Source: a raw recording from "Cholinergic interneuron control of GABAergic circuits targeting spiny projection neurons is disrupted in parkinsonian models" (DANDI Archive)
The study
The authors ask how striatal cholinergic interneurons control GABAergic circuits acting on spiny projection neurons, in healthy mice and Parkinson's disease models. One part images electrically evoked acetylcholine release in 280 µm sagittal brain slices.

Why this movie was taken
It is one of many repeated trials from control and model mice, not chosen for what it shows. This is a control male C57BL/6 mouse (mouse 1, slice 2, field 1, trial 3). Two-photon imaging (920 nm) of GRAB-ACh3.0, a membrane sensor that brightens when it binds extracellular acetylcholine. Left: fluorescence, fixed contrast. Right: dF/F against the 3 s before the pulse, -20% (black) to +150% (white). The field is a 50 µm disc; black corners and central dot are unscanned. The clip runs 0 to 12.28 s, 240 frames, about 0.05 s apart. One electrical pulse is logged at 4.95 s, from a bipolar electrode outside the field. Frames are smoothed over three frames and in space (more on the right), so fast or fine changes are blurred; fine flicker is photon noise. Motion and bleaching are uncorrected; later raw frames are left out. Any drug in this trial is not stated.

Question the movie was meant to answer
Does the acetylcholine signal change around a single electrical pulse in control striatum, and if so when, where and for how long?

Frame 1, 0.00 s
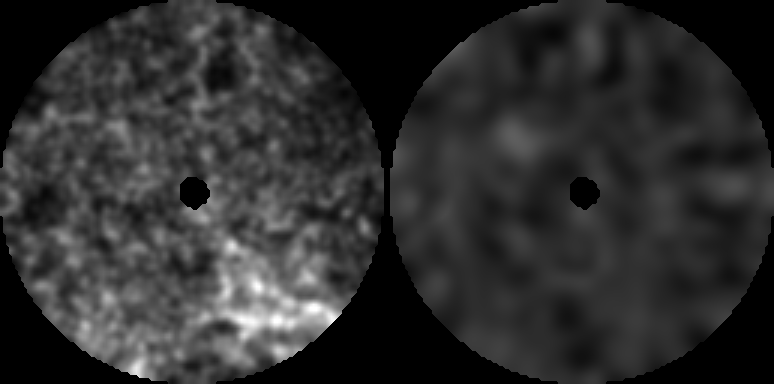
This patch of striatal neuropil is at rest, about 5 s before the pulse. Cholinergic interneurons are only 1-2% of striatal cells, but each sends out a dense, branching axon (PMC11683150), so even a 50 µm field should hold many release sites among the dendrites of spiny projection neurons. In slices these interneurons often fire spontaneously; acetylcholinesterase clears their transmitter, and muscarinic autoreceptors restrain further release. The resting sensor signal may therefore include some tonic acetylcholine, though one frame cannot separate that from unbound sensor fluorescence. The whole disc lies about 8% above the dF/F reference, which is taken from later frames, and this could be unbleached sensor as easily as extra acetylcholine.

GRAB-ACh3.0, built on a muscarinic M3 receptor, sits in cell membranes and outlines a fine mesh of processes. The small dark gaps are probably unlabelled cell bodies, vessels or fibre bundles. The brighter band along one edge stands no higher in dF/F than the rest, so it more likely reflects denser sensor-bearing membrane than extra acetylcholine. The strongest dF/F patch is about 30% above its surroundings, but one frame does not establish spontaneous release.

The pulse should depolarise local axons, including cholinergic ones, and test whether their synchronous release raises acetylcholine, how widely it spreads, and how fast clearance ends it.

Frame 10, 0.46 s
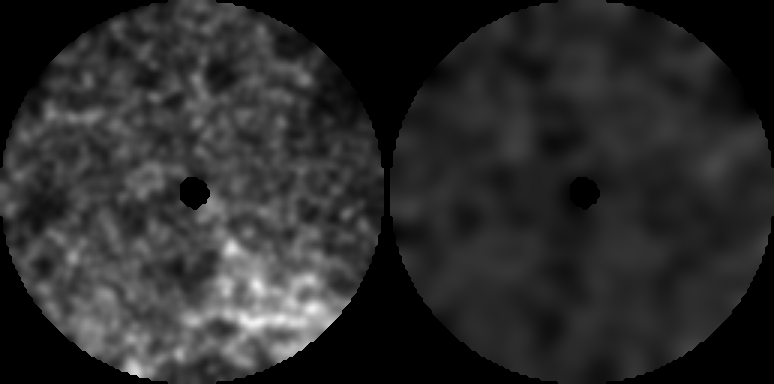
The neuropil stays at rest, with no release event that stands out from the noise. The patch present at the start has fallen to near its surroundings by 0.10 s, and the weak patches that follow mostly change place. A real release site would be expected to fade more slowly than this as acetylcholine leaves the sensor, so photon noise is the better reading.

What does change is slow and shared: GRAB-ACh3.0 dims across the whole disc, from about 8% to 5% above the later reference. Bleaching as scanning begins is the likeliest cause. A falling level of tonic acetylcholine would look the same, so this stretch cannot show whether asynchronous interneuron firing and cholinesterase clearance are in balance. Low release, or single-site events too small to detect, would also be hidden. The denser sensor-bearing membrane along one edge and the dark gaps keep their places, giving a stable background for the pulse.

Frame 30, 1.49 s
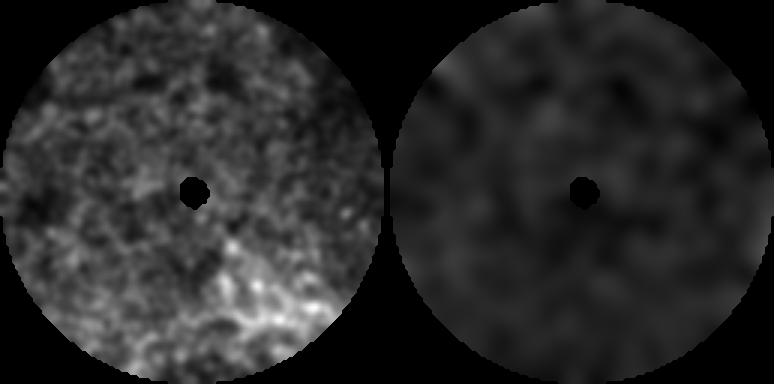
The striatal neuropil shows no release over this second. No part of the disc holds a dF/F rise from one moment to the next, and the weak patches come and go in new places, as photon noise would. The whole field only goes on dimming slowly, from about 5% to 2% above the later reference, probably through bleaching.

The longer quiet stretch adds one point. Cholinergic interneurons in slices commonly fire at about two spikes per second (intervals near 0.45 s in PMC12187130), so axons crossing this field may well have fired during it. If they did, their release was too small, too local or too unsynchronised to lift GRAB-ACh3.0 above the noise. Silent axons would look the same. What can be set aside is a large spontaneous release shared across the field, such as a burst recruiting many cholinergic axons together, because it should have brightened much of the disc for several frames. A field-wide rise after the pulse would therefore stand out clearly from this resting state.

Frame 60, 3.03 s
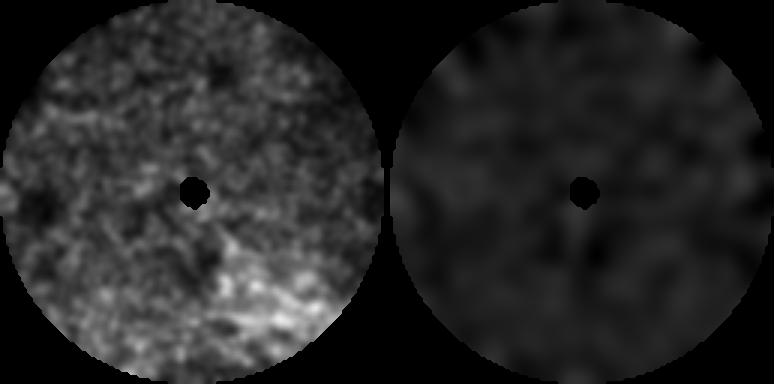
The striatal neuropil stays at rest: over another 1.5 s no acetylcholine rise builds up or holds its place, and the mesh of sensor-bearing membrane keeps its pattern.

The other direction is informative too. Cholinergic interneurons can pause together, and a shared pause should let GRAB-ACh3.0 dim across the field and then recover as firing resumes. The only dimming is the slow slide already under way, now reaching about 1% above the reference, with no separate step or recovery. Bright and dim neuropil share it, which suits bleaching. A slow loss of tonic acetylcholine cannot be excluded, because modelled ambient acetylcholine also falls over seconds when firing stops (PMC8878708). The small dips, such as a brief one at 2.77 s, lie mainly in the dimly labelled neuropil near one edge and do not persist. Weak resting fluorescence makes dF/F noisier there, so they are probably not local losses of acetylcholine.

From about 1.95 s these frames belong to the dF/F reference itself, so their near-zero average is partly built in; the raw fluorescence shows the same slow fall.

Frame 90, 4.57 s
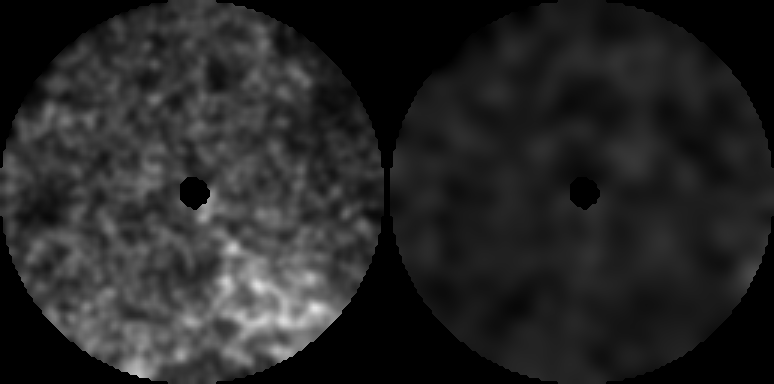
The striatal neuropil shows no release over this interval and is still at rest about 0.4 s before the pulse. Weak dF/F patches do not last: one at the dimly labelled field edge at 4.06 s is gone within about 0.1 s, no longer than a single noisy scan would last after smoothing, so photon noise remains the better reading. The slow dimming of GRAB-ACh3.0 carries the field about 1% below the reference. The mesh of sensor-bearing membrane, its denser band and the dark gaps hold their places, so the tissue is not drifting noticeably.

For the cholinergic axons, this means no large shared release in the previous 4.5 s. That matters because, in other work, acetylcholine restrains its own release through M2/M4 autoreceptors (PMC11683150), and recent release can also deplete vesicles. These terminals are therefore probably not depressed by a recent burst, although ongoing tonic firing, invisible here, could still keep them partly restrained.

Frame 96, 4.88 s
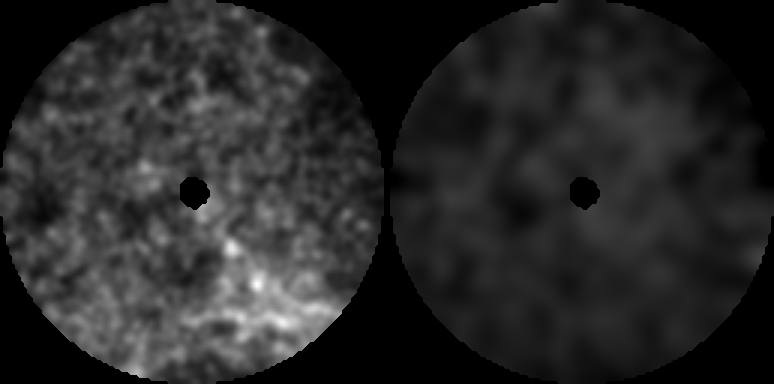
The neuropil stays at rest until about 4.83 s. At 4.88 s a faint, patchy dF/F lift appears over a wide area, mainly from the disc centre into the dimmer neuropil away from the denser sensor-bearing band, while the raw mesh shows no clear brightening. Averaged over the disc it is only about 4 percentage points, but the resting average wanders by less than 1 point, so chance photon noise is an unlikely cause.

This frame should not be read as acetylcholine rising before the pulse. Three-frame smoothing blends in the next scan, from about 4.93 s, which probably includes the pulse at 4.95 s. The lift is most likely the first trace of evoked release carried backward by smoothing: the pulse fires many cholinergic axons together and GRAB-ACh3.0 begins to bind their transmitter. A spontaneous release starting just before the pulse could look similar. Evoked release should grow and spread in the next frames.

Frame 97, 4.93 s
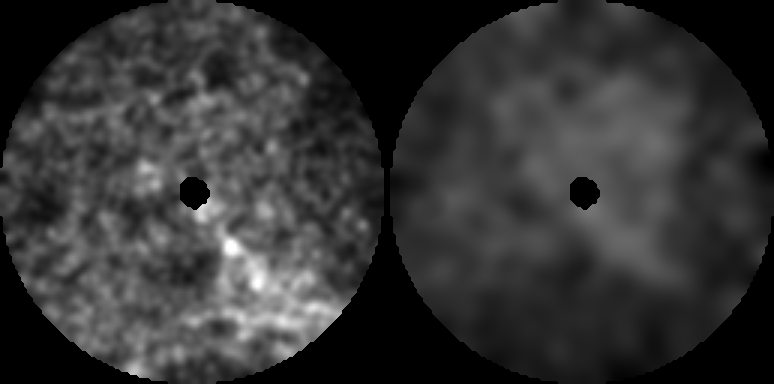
The cholinergic axons are now releasing acetylcholine in response to the pulse. The faint lift at 4.88 s did not vanish as noise would. It has grown to roughly 30-45% dF/F around the centre, fading outward to about 5% at the field edge, and it is broader and stronger than any resting patch. This supports reading that lift as evoked release carried backward by smoothing, since this frame also blends in the scan after the pulse.

The pulse probably triggers spikes in many axons at once, and calcium entry at their varicosities then fuses vesicles. One rise shared across tens of micrometres fits many release sites better than a single one.

The rise is uneven in two ways. The centre leads the edge on nearly all sides, as it would if each scan reached the edge before the pulse and the centre after it, so this is not evidence that acetylcholine spreads outward. Separately, the outer part of the densely labelled band stays near baseline, while the bright strand leading inward from it has already gained about 40%. Local axon density or sensor access could explain that difference, and so, for now, could scan order.

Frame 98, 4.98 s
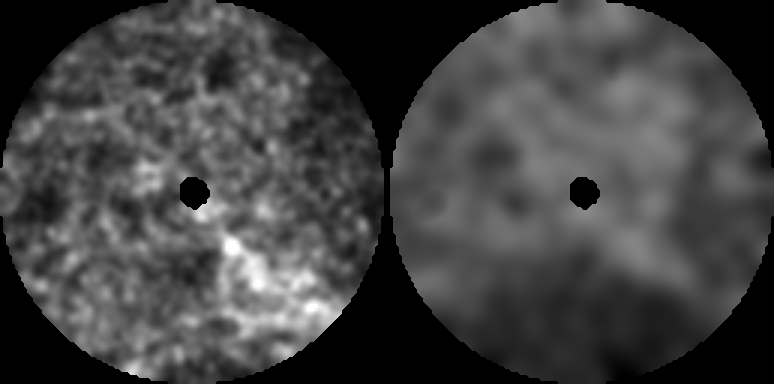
Acetylcholine is still building up, and release now reaches most of the field. Across the centre and the neuropil on the side away from the densely labelled band, dF/F has risen to about 40-60%, and tissue out to that edge, near baseline one frame ago, has caught up. Many cholinergic varicosities probably released almost together, with GRAB-ACh3.0 still binding their transmitter. The rapid catching-up of the edge again fits scan order better than diffusion from the centre; smoothing blurs the onset.

One sector has not caught up. The outer dense band and the moderately labelled neuropil beside it along the same edge gain only about 10%, while the equally bright strand leading inward reaches nearly 60%. A one-sided gap lasting a second frame makes scan order a poor explanation for it. Sensor density does not set it either, because bright strand and bright band differ while bright band and duller neuropil match. Fewer recruited cholinergic axons in that sector is the better guess. Small weak spots elsewhere may be cell bodies or noise.

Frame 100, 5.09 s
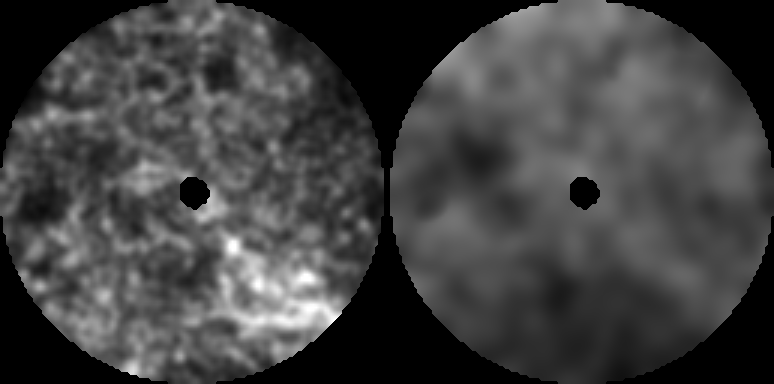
Evoked release has passed its peak, and clearance is already ahead about 0.14 s after the pulse. The field-average GRAB-ACh3.0 signal tops out near 38% at 5.04 s and is about 32% now; central neuropil falls from about 46% to 38%. This drop is several times larger than the resting noise of the average, so it is real. A brief, synchronous burst from cholinergic varicosities fits it better than continuing release. Cholinesterase is probably clearing the transmitter while GRAB-ACh3.0, which lags free acetylcholine, stays partly occupied.

The field is not uniform. Neuropil at the edge opposite the dense band peaks highest, averaging about 60% at 5.04 s with spots above 70%, and then falls with the rest, while the bright inward strand fades toward its surroundings. The sector holding the outer dense band remains weakest, near 10-16%. One weak spot beside the centre has lasted and deepened to near baseline, so noise alone is unlikely; a cell body or locally sparse release is plausible.

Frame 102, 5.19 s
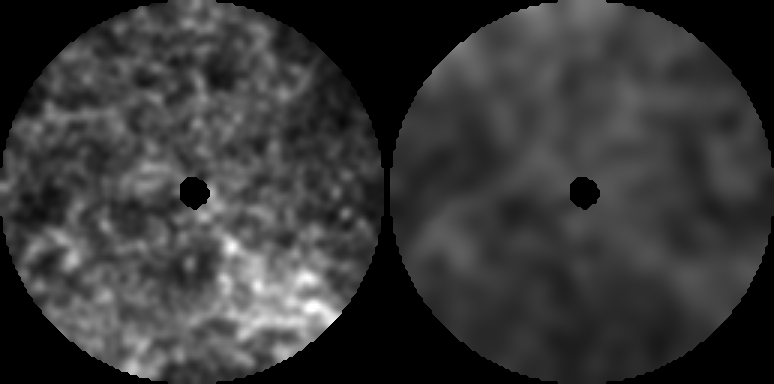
Acetylcholine is being cleared faster than it is released, because the response falls across most of the field. Central neuropil drops from about 38% dF/F to roughly 25% in 0.1 s, and the stronger edge opposite the dense band fades too.

Cholinesterase probably removes the transmitter, with diffusion diluting it, while GRAB-ACh3.0 unbinds; in other striatal slices, inhibiting the enzyme lengthens this sensor's evoked signal (PMC13449880). The response has halved in a little under 0.2 s from its peak. Because sensor dimming lags free acetylcholine, the transmitter itself probably fell at least as fast. The mesh of membrane stays in place, so sideways tissue movement does not explain the drop.

The sector around the outer dense band, which gained little, changes least. The weak zone beside the centre stands out less as its surroundings fall, as expected if less acetylcholine had reached the sensor there. Most of the field remains above baseline.

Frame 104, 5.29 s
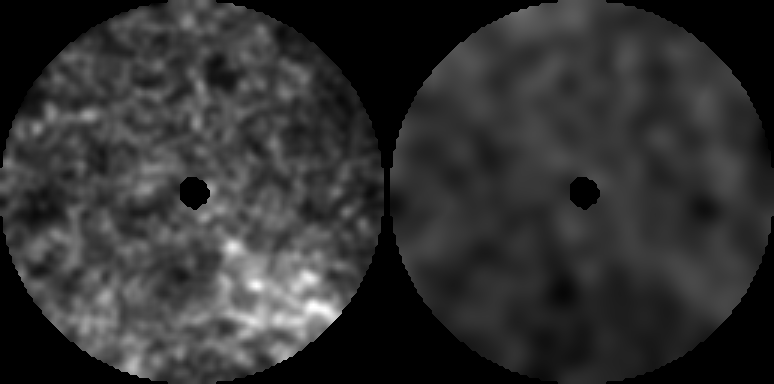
Acetylcholine clearance continues across the field, and GRAB-ACh3.0 is dimming more gently. Central neuropil falls from about 25% dF/F to roughly 15%, a smaller drop than in the previous 0.1 s but again at least a third of what remained. A steady fractional loss is what sensor unbinding would give once cholinesterase has removed most of the free transmitter, though clearance itself could set the same pace. Nothing re-brightens broadly, so there is no sign of a second shared release.

The edge opposite the dense band still holds the most signal, averaging about 20% with stronger patches, probably because it started higher. Neuropil in the sector around the outer dense band is now close to baseline.

Two small spots dip below baseline. Dips of this size also come and go in quiet frames, and the tissue has not shifted, so noise is the likeliest reading. Neither shows acetylcholine falling below its resting level.

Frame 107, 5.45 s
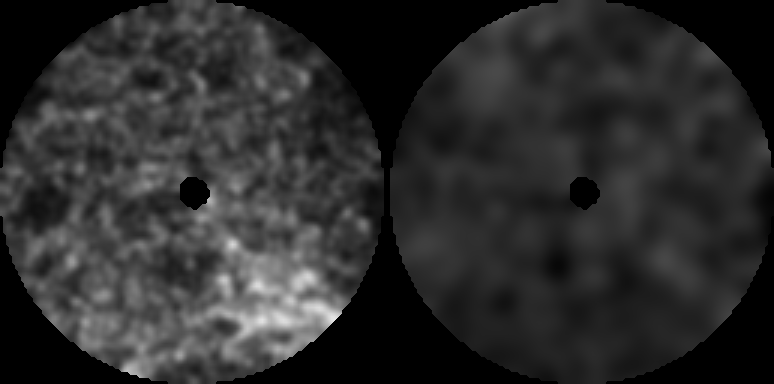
Most of the released acetylcholine has probably now been cleared, and GRAB-ACh3.0 is nearly back to rest 0.5 s after the pulse. Central neuropil falls from about 15% dF/F to roughly 9%, close to what the earlier loss of about a third per 0.1 s predicts. The continued slowing fits a brief release followed by cholinesterase clearance and sensor unbinding, with no sign of sustained release. Free acetylcholine probably fell sooner than the sensor shows.

The regional differences are flattening too. The edge opposite the dense band keeps only patches near 20%, perhaps the tail of its stronger response, but now close to the noise. The dip in dim neuropil fades within about 0.1 s, supporting noise.

A weak streak persists along the inner border of the dense band. That border had responded far more strongly than the band beyond it, so the streak is probably the tail of the same response rather than renewed release. About 7% remains across the field on average, well above the resting noise, so clearance is not yet complete.

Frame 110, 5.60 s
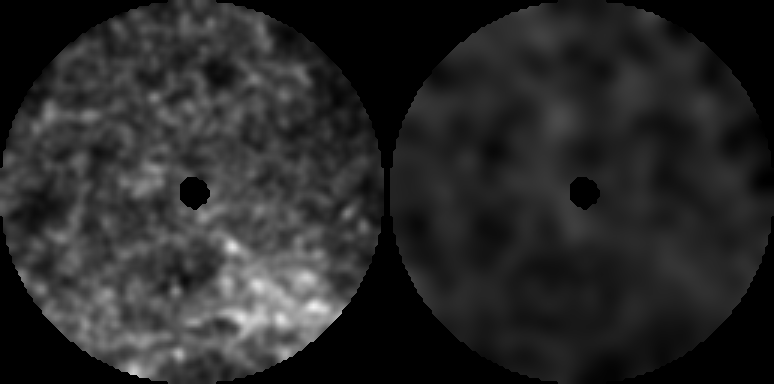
The neuropil is nearly back to its resting acetylcholine signal about 0.65 s after the pulse. GRAB-ACh3.0 averages about 2-3% dF/F across the field, and because the resting signal was itself sliding down before the pulse, roughly a tenth of the peak response probably remains. The patches change place like resting noise. The edge opposite the dense band has lost most of its extra signal, and the streak along the band's inner border has weakened, so neither marks lasting release. The weak zone beside the centre now blends with its surroundings, as expected if it had mainly responded less.

The axons therefore probably gave one brief release that cholinesterase and diffusion ended. The field average is still falling smoothly and does not dip below rest, so a pause in tonic release is not evident, though a brief one could be hidden beneath the tail of the response.

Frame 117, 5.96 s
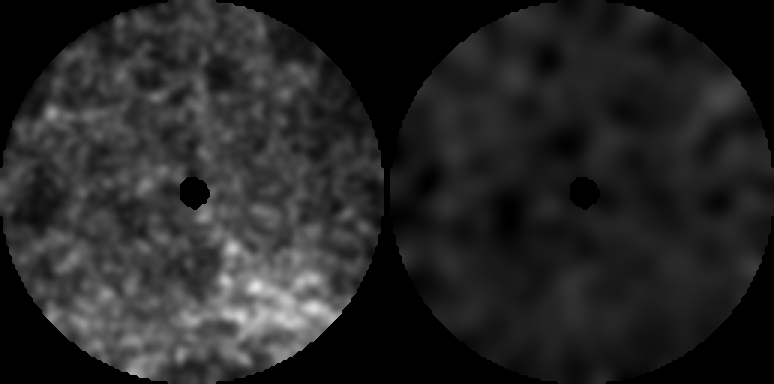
The acetylcholine response has now ended as far as this sensor can show. The small remainder at 5.60 s is lost gradually, and by 5.86-5.96 s, about 1 s after the pulse, GRAB-ACh3.0 sits around 1% below the reference on average. No broad rise follows, so neither a delayed network burst nor prolonged release is evident. One synchronous release ended by cholinesterase and diffusion remains the simplest account.

The field being slightly below the reference does not mean that acetylcholine fell below rest. The signal was already sliding down before the pulse, and carrying that slide forward predicts a value about as low as this or slightly lower. Cholinergic interneurons often pause after strong excitation in other work, for about 0.6-1.1 s after thalamic input in slices (PMC12187130), which could lower tonic acetylcholine, but no dip beyond the slide is seen so far. The small dips near the centre change place and, like the short streak near one edge at 5.91-5.96 s, are too brief to establish a local loss or release.

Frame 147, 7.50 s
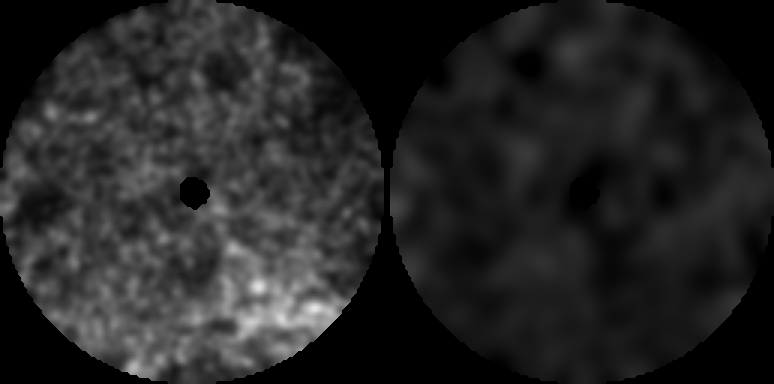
The neuropil stays at its resting acetylcholine signal 1 to 2.5 s after the pulse. GRAB-ACh3.0 averages about 3% below the reference, and its weak bright and dark patches keep changing place, as they did before stimulation.

This stretch bears on the possible pause. In other work, cholinergic interneurons that pause after excitation can resume with a rebound (PMC5670143), but the signal simply settles onto the downward slide it was following before the pulse, with neither a recovery nor an overshoot. Any extra dip was under about 1%. The pause therefore gains no support, although asynchronous firing, or too little tonic acetylcholine for the sensor to report, could hide one. Because the small deficit continues a trend that began before stimulation, the pulse need not have caused it; bleaching is the likeliest reason.

The mesh and dense band keep their positions, so the sensor-bearing tissue has not been lost from view. The dips beside the centre shift between views, so noise explains them best.

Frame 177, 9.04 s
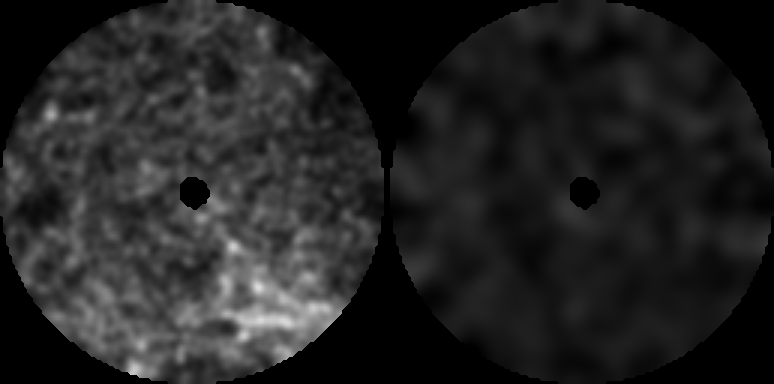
The neuropil remains at its resting acetylcholine signal about 2.5 to 4 s after the pulse. GRAB-ACh3.0 goes on sliding very slowly, from about 3% to 4% below the reference, with no shared rise. The most noticeable patch, in the dim neuropil near one edge at 8.27 s, is gone within about 0.1 s, and weak resting fluorescence makes noise likelier there.

The slow deepening of the deficit says something about its cause. Pauses of cholinergic interneurons in slices last roughly a second after brief excitation (PMC12187130), so a pause should have ended by now and let the signal recover. Bleaching, which adds up with scanning, explains it better than a pulse-evoked loss of acetylcholine. This quiet does not show that the terminals are ready to release fully again: vesicle depletion and autoreceptor inhibition can outlast clearance, and only a second pulse would test that.

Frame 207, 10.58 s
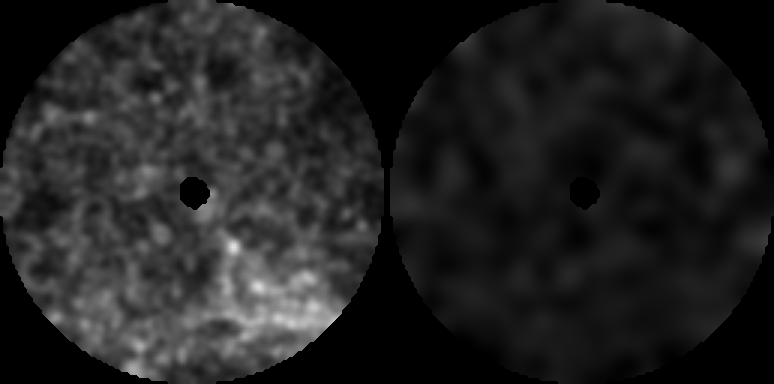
The neuropil stays at its resting acetylcholine signal about 4 to 5.6 s after the pulse, with no shared release. One local patch deserves more care: in the neuropil at 10.07 s, dF/F stands 15-20% above its surroundings for about 0.3 s, longer than single-scan noise would last. A small spontaneous release from a few varicosities could look like this, but equally strong local dips occur in quiet frames, so it is not established.

The quiet after the response is now longer than the quiet before the pulse. In over 10 s, the only shared release seen is the one timed to the pulse, so a chance spontaneous burst becomes a less likely explanation for it. Synchronous firing of cholinergic axons here probably needed the electrical drive, though one trial cannot prove that.

The deficit goes on deepening by about half a percent per second, to about 5% below the reference. A steady, shared loss of this kind is what continuing bleaching should give; a slow fall in tonic acetylcholine would look the same.

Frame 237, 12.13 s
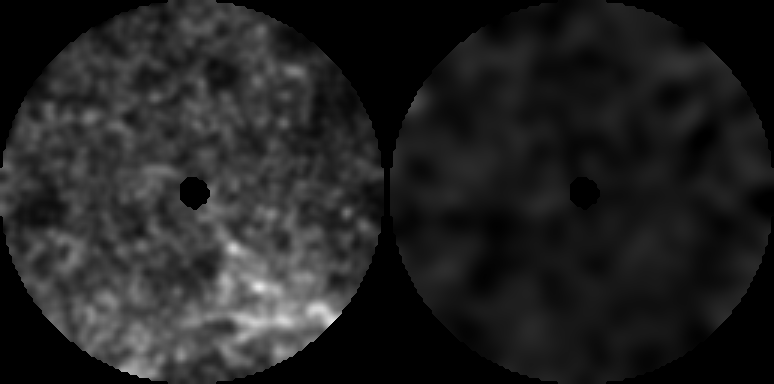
The neuropil stays at its resting acetylcholine signal until about 7.2 s after the pulse, with no shared release. The GRAB-ACh3.0 signal ends this stretch about 5-6% below the reference, still on its slow slide. The small patch at the field edge at 12.13 s is weak and brief, so it does not establish release. The dense band keeps its place and its sharpness only flickers within its usual range, so nothing points to a focus change; bleaching remains the likeliest cause of the slide.

In this trial, one pulse was followed by one acetylcholine rise across most of the field, weakest in the sector around the outer dense band. It peaked within about 0.1 s, halved in about another 0.2 s and was largely gone by 0.65 s. Probably many cholinergic varicosities released together, then cholinesterase and diffusion removed the transmitter. The movie cannot tell whether the pulse excited these axons directly or through other inputs, and cholinesterase's part was not tested here.

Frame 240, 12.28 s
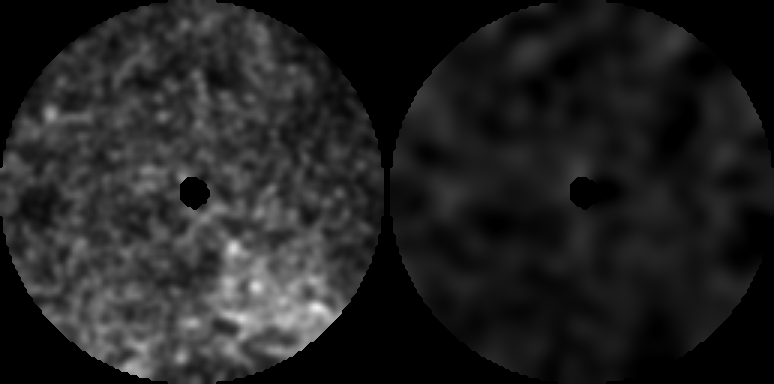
The neuropil did not visibly change and ends the clip at its resting acetylcholine signal, about 7.3 s after the pulse. GRAB-ACh3.0 shows no shared rise and no faster fall than its slow slide. An elongated dip in the dim neuropil stays in roughly the same place over these views, but they span only 0.15 s and share smoothed scans, and resting fluorescence is weak there, so it does not establish a local loss of acetylcholine. The small dip beside the centre is likewise too brief to interpret.

The dense band softens slightly within about 0.1 s while its dF/F barely changes, no more than it has done throughout, so this is probably noise rather than a change of focus. Since the first second after scanning began, the field has lost fluorescence gradually both before and after the pulse, so the final deficit is best explained by bleaching, although a slow fall in tonic acetylcholine is not excluded.

The axons' one clear shared release is still the one that followed the pulse. Whether the terminals could release as strongly again was not tested.

